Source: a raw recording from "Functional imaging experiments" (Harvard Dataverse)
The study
27 tethered Drosophila, each expressing GCaMP6s and tdTomato in one mushroom body output neuron type (MBON03, MBON04 or MBON22), were imaged by two-photon microscopy in five 5-minute trials: alone, before, during, and 1 h and 2 h after a second fly entered the arena. Housing (single or group) is inferred from file labels.

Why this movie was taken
It is epoch 1 of 5, the alone control, 10 min after mounting, for a single-housed (inferred) adult female, head-fixed on an air-supported ball. One plane shows neurites of MBON22 (MBON-calyx). Top, green: GCaMP6s (calcium). Middle: GCaMP6s dF/F, black (0 or less) through purple and orange to pale yellow (3 or more); F0 is each pixel's 20th percentile, with dim pixels damped. Bottom, magenta: tdTomato, calcium-insensitive. There are 300 frames, 1.00 s apart, 0 to 300.6 s, each the mean of 8 raw frames; 0.386 µm/pixel; orientation unknown. There is no timed stimulus, and walking is not shown. Frames are rigidly aligned on tdTomato and smoothed, with edges filled by reflection. Drift, deformation and bleaching are uncorrected, so changes shared with tdTomato may not be calcium. The authors excluded the first minute because scan onset appeared to affect fluorescence.

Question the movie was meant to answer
Does calcium in MBON22 neurites vary while the fly is alone, and if so where and when, as a baseline for the later trials?

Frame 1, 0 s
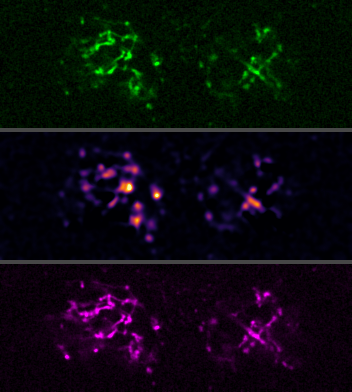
MBON22 is a mushroom body output neuron, with one cell per hemisphere, whose dendrites branch in the calyx, where projection neurons bring mainly olfactory input to Kenyon cell dendrites. The two separate, branching arbors here are therefore probably the left and right neurons, cut by one optical plane into lengths of neurite and bright, possibly varicose spots. From other work, Kenyon cells are cholinergic; their input should depolarise an MBON and let calcium in through nicotinic receptors and voltage-gated channels. GCaMP6s reports that calcium slowly, over about a second or more, so single spikes will not be resolved. tdTomato marks the same membranes whatever the calcium. With no second fly, this trial asks what MBON22 does spontaneously or with the fly's own internal state and movement.

At scan onset both arbors sit above their own later low level. The rise is patchy: it is strongest at a few spots in one arbor and at the branch crossing of the other, while some neurites bright in tdTomato, such as the outer tips, show almost none. That could be raised, compartmentalised calcium. However, this is within the minute the authors excluded, and a scan-onset effect, later bleaching or focus drift could also lift dF/F, so activity cannot yet be concluded.

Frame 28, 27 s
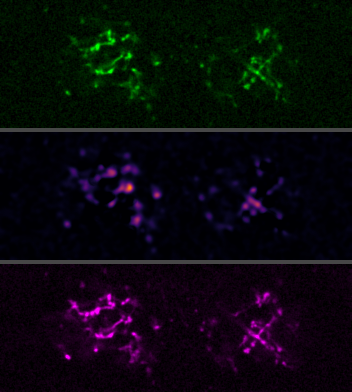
Both MBON22 arbors dim in GCaMP6s by roughly 10 to 20% in the first 5 to 6 s, although tdTomato falls less and the same neurites stay in focus. That shared, fast decay is what a scan-onset effect would give, though calcium falling from a raised starting level is not excluded. The brain then stays near one depth until about 20 s and slides through the focal plane to 27 s. The thin upper neurites of one arbor fade from both channels, a beaded branch sharpens, and the isolated varicosity between the arbors dims in dF/F and tdTomato alike. The fly's own movement, such as a postural shift, could do this, but behaviour is not shown.

A few outer neurites behave differently. In the first arbor's outer tip and small outer spot, GCaMP6s dips with scan onset and then climbs about threefold from 5 s to 26 s, while the spot's tdTomato stays level. An outer branch end of the second arbor rises with them relative to its tdTomato. Focus does not explain this, so calcium probably rises slowly in these neurites on both sides. Recovery from the scan-onset effect could contribute.

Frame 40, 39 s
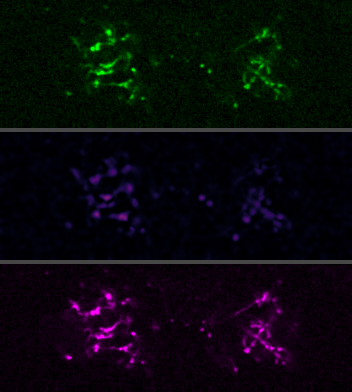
MBON22's main branches show no separable calcium event; the brain shifts back and forth through the focal plane, then moves to a different depth. The dF/F hot spots in both arbors recover at 29 s, weaken at 31 s, return at 33 s and then fade through 39 s. tdTomato follows: a thin neurite on the second arbor appears at 31 s, recedes at 33 s and stays from 35 s, as the isolated varicosity between the arbors fades. By 39 s, a lower branch in the first arbor, two midline-side varicosities and a loop beside the crossing are sharp in both channels. Small body or muscle movements probably displace the brain, followed by a slower settling.

The outer neurites pass their calcium peak. GCaMP6s in the first arbor's outer spot eases by nearly a fifth from about 27 to 38 s while its tdTomato barely changes, and the outer tip eases too. Even at their peak, both have only about a third of the GCaMP6s-to-tdTomato proportion of the other neurites, perhaps from lower resting calcium, less indicator or a different labelled cell.

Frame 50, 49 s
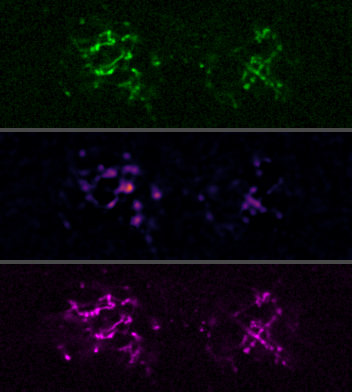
MBON22's main branches again give no calcium event that can be separated from movement; the brain appears to alternate between two depths. dF/F in the first arbor jumps by 41 s, eases through 42 to 44 s, is low at 46 to 47 s and jumps again by 49 s. Each jump brings back the same hot branch end and the isolated varicosity between the arbors, and both also strengthen in tdTomato. Meanwhile the first arbor's lower branch and the two midline-side varicosities weaken in both channels. A rise in input shared across the neuron would not make tdTomato-labelled neurites appear and vanish in this way.

The return of the earlier pattern corrects my suggestion of slow settling: the displacement seen at 39 s is reversible within about 2 s. Repeated muscle contractions or posture changes are a plausible cause, but only a guess. The hot branch end stands out most in dF/F, yet its GCaMP6s keeps a constant proportion to tdTomato, so it shows no local calcium rise. The outer spot and the second arbor's outer branch end go on losing GCaMP6s relative to tdTomato, so calcium there is probably still clearing.

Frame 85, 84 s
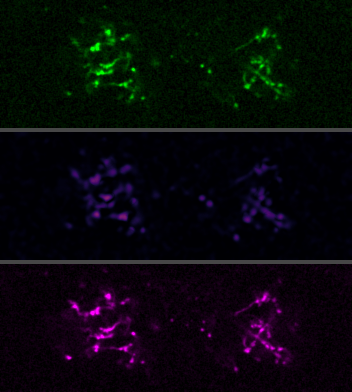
MBON22 now gives a modest calcium rise that focus does not explain. While the brain holds one depth from about 57 to 70 s, GCaMP6s in neurites of unchanged tdTomato increases by about 10% in the first arbor and 5% in the second around 66 s. The outer neurites change far more: in the first arbor's outer spot GCaMP6s nearly doubles from 60 to about 74 s at steady tdTomato, then falls back by 81 s. The outer tip and the second arbor's outer branch end rise and fall at the same times. Shared spontaneous input, or input linked to the fly's own behaviour, could raise calcium on both sides at once; this is now past the excluded first minute.

The large dF/F swings are still movement. dF/F dips at 55 s, is high in both arbors around 66 to 72 s and falls by 84 s as the isolated varicosity fades and the first arbor's lower branch, the midline-side varicosities and the second arbor's thin neurite sharpen in both channels. Hot spots mark neurites that often leave focus: their 20th-percentile F0 is near background, so merely returning raises dF/F.

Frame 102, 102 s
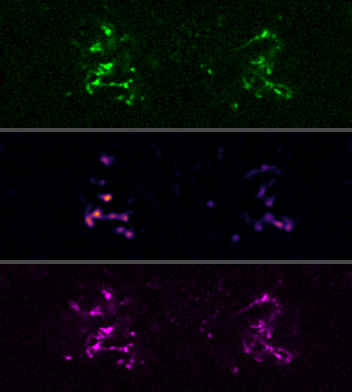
MBON22 still shows no calcium event separable from movement; the brain probably holds near one depth until 92 s, then flips between two. Both arbors keep a low, widespread dF/F through 92 s, then at 96 s it concentrates in a few intense spots in the first arbor and at the second arbor's lower loop. The widespread pattern returns by 99 s, and nearly the same spots reappear by 102 s. tdTomato follows the same alternation: the first arbor's lower-side curve and the second arbor's loop sharpen, while the first arbor's upper neurites and one arm of the second's crossing fade.

Such a repeatable switch in both hemispheres fits the whole brain moving, and supports the low-F0 explanation for hot spots. In other fly preparations, proboscis extension and head-muscle contractions displace the brain; either is only a guess here. Movement could also bring real input to MBON22, so calcium coupled to the same acts remains possible.

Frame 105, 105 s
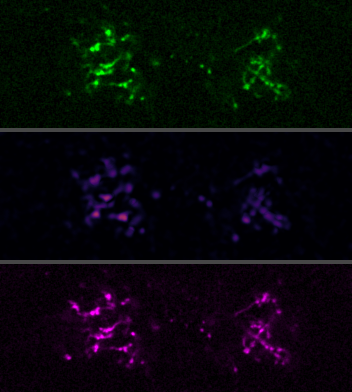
MBON22 still shows no calcium event separable from movement; the brain probably slides through the focal plane and back. The first arbor's intense dF/F spots weaken at 103 s, regain strength at 104 s, then give way by 105 s to a weaker, more widespread pattern. In tdTomato, the first arbor's upper and outer neurites strengthen by 105 s while its lower-side curve fades. The second arbor's crossing sharpens as its lower loop becomes less distinct, and the isolated varicosity between the arbors faintly returns in both channels.

GCaMP6s typically takes a second or more to decay, so this quick fall and recovery, matched by tdTomato, suits displacement better than calcium leaving and re-entering the neurites. The mixed patterns at 103 and 104 s make my strict "flip between two depths" too simple: the brain may move by graded amounts, or shift within a one-second average. A small calcium change accompanying the movement remains possible.

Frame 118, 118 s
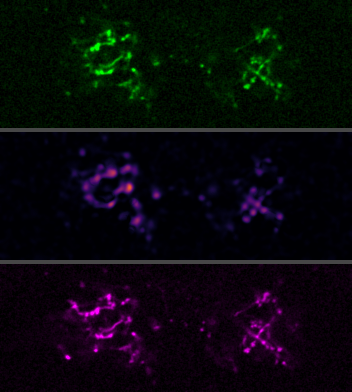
MBON22's main branches show no calcium event separable from movement; the brain most likely passes through graded depths between 111 and 118 s. The first arbor's lower-side dF/F spots strengthen to 111 s, give way to a weak, widespread pattern at 114 s, partly return at 116 s, then yield by 118 s to a ring of neurites, the hot branch end and the isolated varicosity. tdTomato follows: the upper neurite becomes continuous as the lower branch fades, and the second arbor's crossing gains its other arm while its loop recedes. Different neurites being "active" at each end of the movement, with weak dF/F between, fits F0 being set near the middle depth better than input switching between branches.

The outer neurites go the other way. From about 113 to 118 s GCaMP6s in the first arbor's outer spot falls by about a third and in the outer tip by less, although tdTomato in both strengthens slightly. The second arbor's outer branch end also loses GCaMP6s relative to tdTomato. Refocusing should have brightened them, so calcium is probably falling in these neurites on both sides.

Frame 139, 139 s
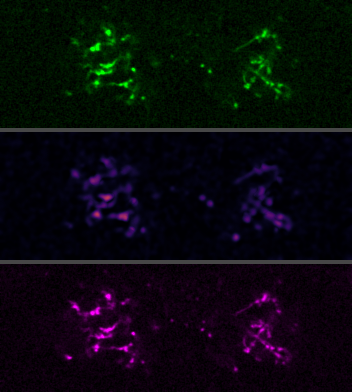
MBON22's outer neurites pass a calcium low near 120 s and recover, and a modest rise then follows in both arbors. GCaMP6s in the first arbor's outer spot falls to less than half its 113 s level at 120 s, then more than doubles by about 124 to 130 s at steady tdTomato. The outer tip and the second arbor's outer branch end recover with it. Around 128 s, with the brain holding one depth and tdTomato unchanged to within 1%, GCaMP6s in the main branches also rises by about 5% on both sides. Input shared by the two hemispheres is the simplest explanation, but its source is not shown.

The stronger dF/F pattern is again focus. The brain moves further in the same direction after 118 s and lingers until about 132 s, as the hot branch end, the isolated varicosity and the second arbor's crossing brighten. It then slides through an intermediate plane at 135 s to another by 139 s. The first arbor's upper neurite breaks up as its lower branch sharpens, and the thin neurite, loop and midline-side varicosities strengthen, in both channels. A hold of many seconds suits a maintained posture or slow settling better than a brief twitch, though this is a guess.

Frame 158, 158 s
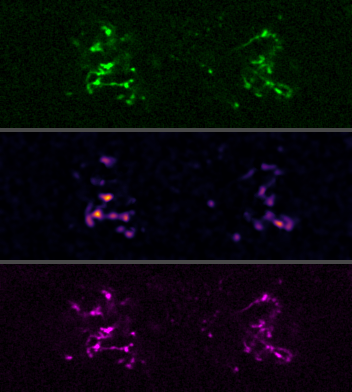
MBON22's main branches show no calcium event separable from movement, but its outer neurites dip and recover once more. After a brief excursion at 142 s, the brain probably drifts slowly through the focal plane until 158 s. At 142 s dF/F spreads over the first arbor's upper and inner neurites, and the second arbor's crossing sharpens, but both reverse by 145 s. dF/F then builds stepwise at the first arbor's lower-side spots and the second's loop, strongest at 158 s, while other neurites of the same cells lose signal. In tdTomato the lower-side curve and loop sharpen as the crossing fades, and one of the two midline-side varicosities nearly disappears. Slow postural relaxation or tissue settling could do this over about 13 s, though both are guesses.

In the first arbor's outer spot, GCaMP6s falls to about half its 141 s level near 146 s, more than doubles by 151 s and subsides again by 158 s. tdTomato changes much less, and the outer tip gains GCaMP6s with the spot. A slow rise and fall of local calcium probably underlies this, although part of it comes with the drift.

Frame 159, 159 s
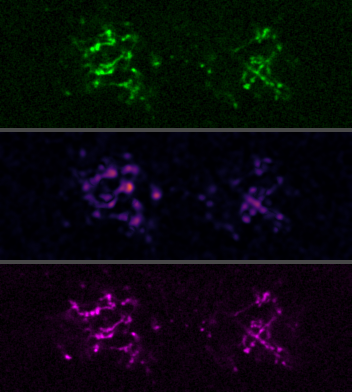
MBON22 shows no calcium event separable from movement; the brain most likely snaps through the focal plane within about a second, ending the slow drift. The first arbor's lower-side dF/F spots collapse as a ring of its upper and inner neurites, the hot branch end and the isolated varicosity light up, and the second arbor's signal shifts from loop to crossing. tdTomato makes the same exchange: the upper neurites become continuous, the lower-side curve and loop fade, and the second midline-side varicosity returns.

GCaMP6s would normally clear more slowly than this, which weakens the idea that the preceding ramp was mainly calcium. A slow slide followed by a quick reset could reflect gradual relaxation and then a muscle contraction or posture change, though this is a guess. The first arbor's small outer spot stays visible in tdTomato at both depths with almost no dF/F, giving no sign of a neuron-wide rise, but its GCaMP6s is too dim to exclude one.

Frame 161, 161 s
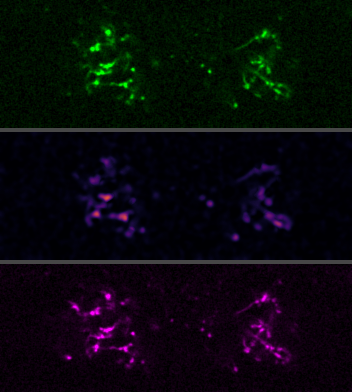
MBON22 again shows no calcium event separable from movement; the brain most likely moves back most of the way through focus by 160 s, with a smaller adjustment by 161 s. The first arbor's ring, hot branch end and isolated varicosity lose dF/F, while its lower branch, the second arbor's loop and its thin upper neurite gain it. tdTomato shows the same exchange as the upper neurites and crossing break up and the lower branch, thin neurite and loop sharpen.

The snap at 159 s was therefore a brief excursion rather than the lasting reset I suggested. The return is partial, since both midline-side varicosities remain visible, unlike at 158 s. A fast return with a small tail could reflect a brief muscle contraction followed by relaxation, though this is a guess. The lower midline-side varicosity and the spot below the second arbor brighten, but their GCaMP6s stays in the usual proportion to tdTomato, so refocusing suffices and no local calcium rise is needed.

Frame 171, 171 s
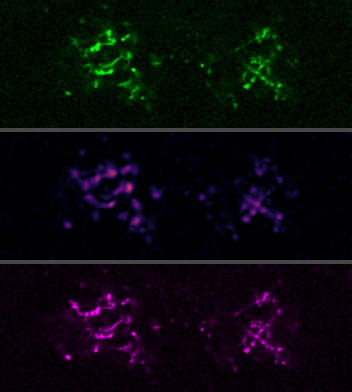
MBON22's recording now shows its clearest calcium rise, strongest in outer neurites and shared by both hemispheres. From 165 to 170 s GCaMP6s in the first arbor's outer spot and outer tip rises two- to threefold while their tdTomato barely changes, and it stays high at 171 s. The second arbor's outer branch end brightens at the same time. Its tdTomato also grows, but GCaMP6s grows far more. In the main branches of both arbors GCaMP6s gains only about 5% beyond tdTomato. Elsewhere movement dominates: by 163 s the lower branch and the second arbor's loop give way to the ring and crossing in both channels, with small wobbles at 166 and 169 s. The outer signals climb through both wobbles, so focus does not drive them.

A rise over about 5 s, on both sides of the brain, is within GCaMP6s's reach and suggests common input or a shared internal state. The outer neurites change much more than the rest, so calcium is either compartmentalised within MBON22 or belongs partly to another labelled cell pair. Sparse indicator alone, which I suggested earlier, cannot explain the change. Behaviour is not shown, so the trigger is unknown.

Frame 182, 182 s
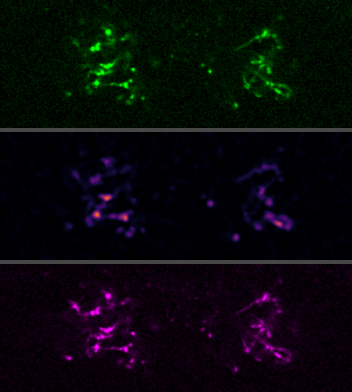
MBON22's outer calcium rise persists. The first arbor's outer spot and outer tip dip slightly near 174 s, recover by 177 s and keep raised GCaMP6s relative to tdTomato to about 181 s, with some decline by 182 s. The second arbor's outer branch end also stays high relative to tdTomato. The main branches of both arbors hold their small gain. A plateau of more than 10 s is too long for one brief GCaMP6s transient, so the calcium entry was probably sustained or repeated. Tip and spot broadly change together, consistent with one cell or one source of input.

Elsewhere the brain most likely holds one depth to 175 s, passes through an intermediate plane at 177 s, shifts by 178 s, partly returns at 180 s and moves further by 182 s. In both channels the first arbor's upper ring and isolated varicosity fade, its lower branch and the second arbor's loop sharpen, and the crossing recedes. The outer signals survive the shift at 178 s, which argues against refocusing as their cause. The spot below the second arbor brightens in step with its tdTomato, so refocusing explains that one.

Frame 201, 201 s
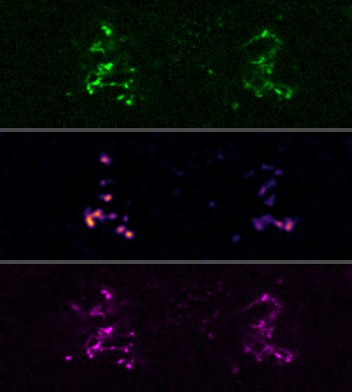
MBON22's outer calcium rise now ends. In the first arbor's outer spot and tip GCaMP6s drops near 183 s, rebounds at 185 to 186 s and then declines to less than half by 196 s. The spot's tdTomato falls far less over that decline, about a fifth. The tip also leaves focus, yet it loses more GCaMP6s than tdTomato. The main branches of both arbors lose about 5% of their GCaMP6s beyond any tdTomato change as the event wanes near 183 s. Decline over about 10 s is slow for GCaMP6s alone, so input probably tapered off rather than stopping at once.

The brain meanwhile wobbles about one depth until 191 s, then slides over about 10 s past the depth reached at 158 s. dF/F spreads across the first arbor's upper and outer neurites at 185 and 191 s but narrows at 188 s. From 195 s it concentrates progressively at the lower-side spots and the second arbor's lower loop, and is strongest at 201 s. tdTomato follows: the lower-side curve sharpens while the outer tip and both midline-side varicosities weaken. A second slow slide in the same direction suggests a recurring posture change or muscle relaxation, though this is a guess.

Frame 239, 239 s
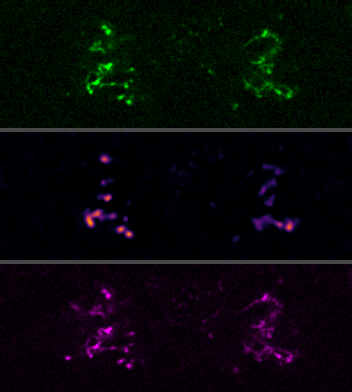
MBON22 shows little sign of spontaneous calcium change while the brain stays mostly near the 201 s depth. Short excursions near 205, 212, 220 and 227 s interrupt this hold. dF/F at the first arbor's lower-side spots eases by 214 s, recovers by 226 s, peaks at 233 s and slips slightly by 239 s, with only small changes in the second arbor. At 220 s these spots give way to a weak, widespread pattern in both neurons, while the first arbor's upper neurites and outer tip and a midline-side varicosity strengthen in tdTomato. All of this reverses by 226 s.

The near-identical patterns at 201 and 239 s allow comparison at roughly matched focus. GCaMP6s there differs by no more than about 5%, so calcium in these neurites is fairly steady, although brief events could have been missed. The long hold suggests a maintained posture, though this is a guess. The outer spot stays in focus, and its GCaMP6s remains low throughout, about a third of its 170 s peak, while tdTomato keeps about three quarters. These neurites are therefore probably in a quiet state of more than half a minute. The spot below the second arbor sharpens again at 220 s in both channels, favouring refocusing there.

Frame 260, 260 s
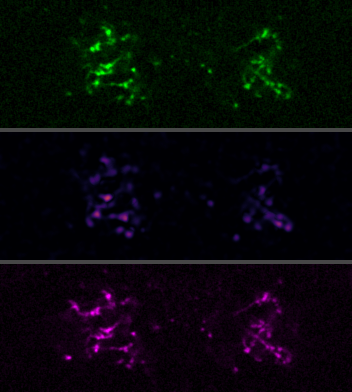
MBON22 shows no calcium event separable from movement; the long hold near one depth ends, and the brain most likely rocks through the focal plane in progressively larger excursions. The first arbor's lower-side dF/F spots peak at 243 s, weaken at 246 s, recover by 249 s, weaken again at 253 s, return by 257 s and give way by 260 s to a weak pattern spread across both neurons. tdTomato follows each swing: the first arbor's upper neurite and outer tip, the second's crossing and both midline-side varicosities strengthen as the lower-side curve recedes.

Repeated returns to nearly the same pattern fit a brain moving between positions better than input switching between branches. Rhythmic muscle contractions could drive this, though that is a guess. The spot below the second arbor becomes compact in both channels with each excursion, again favouring refocusing. The outer tip and outer spot stay weak in dF/F despite bright tdTomato, so nothing like the 168 s candidate recurs, although a small movement-linked rise could be hidden.

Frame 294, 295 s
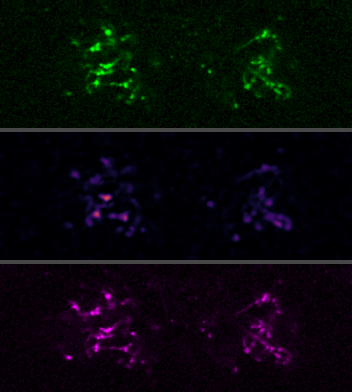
MBON22's outer neurites show another calcium rise. After a brief, smaller rise near 261 s, GCaMP6s in the first arbor's outer spot falls to a low by 268 s. It then more than doubles from about 270 to 274 s, at steady tdTomato and steady depth. The outer tip nearly doubles with it, and both keep most of the gain to 295 s. The second arbor's outer branch end also climbs, though its signal there is noisy. Slight refocusing is unlikely, because both neurites brighten while the plane hardly moves. Sustained input or a maintained internal state could hold calcium up for 20 s; movement is not shown.

The main branches change by only a few per cent, so any rise shared across both neurons is small. Elsewhere movement explains the pattern: the lower-side spots intensify at 266 s, spread into the ring by 277 s and partly re-form by 295 s, with matching tdTomato changes. The brain holds near one depth from about 269 to 290 s and makes a brief excursion near 292 s.

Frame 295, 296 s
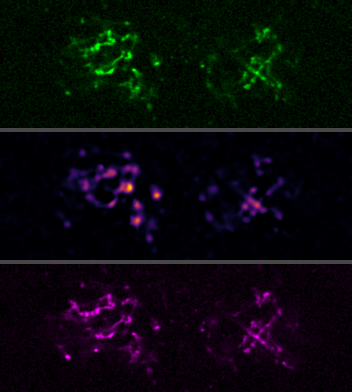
MBON22 shows no new calcium event separable from movement; the brain most likely snaps through the focal plane within about a second, much as at 159 s. In both channels the first arbor's lower branch gives way to continuous upper neurites, the hot branch end and the isolated varicosity, while the second arbor's thin neurite and loop yield to its crossing. Faint curved neurites also emerge on the second arbor's midline side as the spot below it disappears. Such an exchange in both hemispheres at once suits a sudden muscle contraction or posture change, though that is a guess.

The first arbor's outer tip becomes more diffuse as its neurites shift through focus, but GCaMP6s across the tip and its branch keeps its proportion to tdTomato. The outer spot also keeps its raised GCaMP6s. The calcium rise that began near 270 s in these outer neurites has therefore probably not ended; only the plane has changed.

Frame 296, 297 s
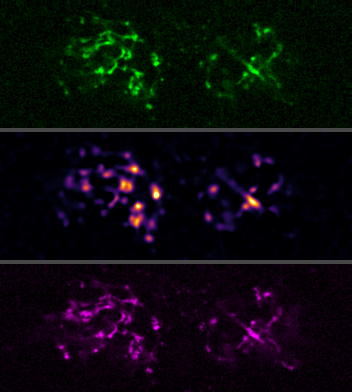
MBON22 still shows no calcium event separable from movement. The brain most likely keeps moving through the focal plane in the same direction, so the jump at 296 s was only the first part of a displacement lasting longer than the one second I gave it.

dF/F climbs in both neurons at once: at the first arbor's upper branch end, hot branch end and beaded lower cluster, in the isolated varicosity, and along one arm of the second arbor's crossing. tdTomato reveals the same new anatomy. The varicosity enlarges, the cluster resolves into beads, and the arm becomes a thicker neurite tapering toward the midline, possibly a main dendritic trunk, while the other arm breaks up. Neurites seldom in focus would have low F0, exaggerating these rises.

A two-second climb across both arbors would also suit GCaMP6s following shared, movement-linked input. Over this last step, however, GCaMP6s and tdTomato change by nearly the same fraction in each arbor, so refocusing accounts for the climb and any added calcium must be small. The outer tip and spot keep the raised GCaMP6s they had before the jump.

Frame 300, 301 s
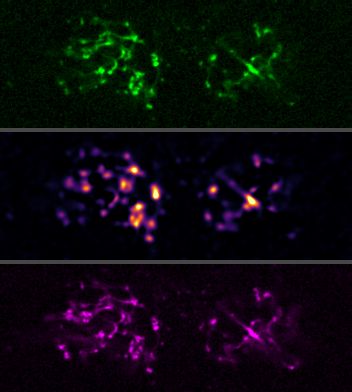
MBON22 shows no new calcium event separable from movement. The brain probably finishes its displacement by 298 s and holds nearly the same depth until the trial ends at 301 s. By 298 s, the first arbor's beaded lower cluster, the isolated varicosity and the second arbor's upper midline-side varicosity gain dF/F. In tdTomato that midline-side varicosity also strengthens, the second arbor's trunk stands out as the crossing's other arm fades, and an outer neurite end below it sharpens. A thin process now leads from the isolated varicosity toward the first arbor in both channels, so it probably belongs to that neuron and was "isolated" only by the optical section.

The brain is back near its depth of the first 20 s, so the two ends of the trial can be compared. In neurites seen at both times GCaMP6s is now about 20 to 28% brighter on both sides, while tdTomato is about 15% dimmer. Bleaching can explain the tdTomato loss but not the GCaMP6s gain. Resting calcium in MBON22 is therefore probably higher at the end, although recovery from the scan-onset effect or an imperfect depth match could contribute. The large dF/F here is still mostly focus, so dF/F alone is an unreliable baseline for the social trials.

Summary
MBON22 has its dendrites in the mushroom body calyx, the posterior pedunculus and part of the lateral horn (PMC4273437). From other work, cholinergic Kenyon cell input should depolarise it and admit calcium, which GCaMP6s reports slowly; tdTomato shows which neurites are in focus. The two arbors are probably the left and right neurons.

The brain moved through focus all trial, in both hemispheres together, and this causes most of the dF/F pattern. It stayed near one extreme depth for 20 s, then drifted unevenly, with returns near 57 to 72 s and 123 to 132 s and a snap at 159 s. It reached the opposite extreme from 201 to about 243 s and jumped back at 296 to 298 s. Beneath this, GCaMP6s fell at scan onset. It later rose modestly in both arbors and rose and fell strongly in a few outer neurites.

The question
Yes, calcium probably varies while the fly is alone, in two ways. First, a set of outer neurites shows slow rises lasting seconds to tens of seconds, while tdTomato changes much less: the first arbor's outer tip and spot and an outer branch end of the second arbor. They are high around 15 to 40, 70 to 78, 124 to 132, 150 to 154, 168 to 190 and 274 to 301 s, and low near 5, 60, 120, 146, 162 to 165 and 268 s. The spot is also low from about 200 to 255 s; the second arbor's end is then too far out of focus to judge. The 165 to 170 s rise is the clearest, at two- to threefold. Second, the main branches change together on both sides by about 5 to 10% at matched focus, upward near 66, 128 and 168 s and downward near 183 s. They are about 20 to 28% brighter at the end than at 8 to 18 s. The trigger is unknown, because behaviour is not shown, and scan onset may explain the first changes.

A usable baseline needs comparison at matched depth and a correction for bleaching. At matched depth tdTomato fades by about a fifth during the trial, and fades similarly in two later trials, so a simple GCaMP6s-to-tdTomato ratio drifts upward by itself.

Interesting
1. The outer neurites have about a third of the usual GCaMP6s-to-tdTomato proportion, yet fluctuate most and in step across hemispheres. A similar outer set appears in this fly's next trial and 1 h into the encounter. They could be a low-calcium compartment of MBON22 or another labelled cell pair. I am confident of the mismatch and the shared fluctuation, not of identity. Single-cell labelling, GCaMP staining and calcium saturation with an ionophore would separate these.

2. The brain snaps through focus within 1 to 3 s at 159 s, after a slow slide, and at 296 s, after a long hold and a brief excursion. Muscle contraction, perhaps of the proboscis, is a plausible cause; other imaging work immobilises the proboscis to reduce head motion (PMC8846588). I am confident of movement, not its source. Filming the fly during volumetric imaging, with and without proboscis immobilisation, would test it.

3. MBON22 neurites form a beaded cluster and loops (301, 102 and 239 s). They might curve around projection neuron boutons, near Kenyon cell claws. This is a guess; co-labelling boutons or checking the electron-microscopy connectome would test it.

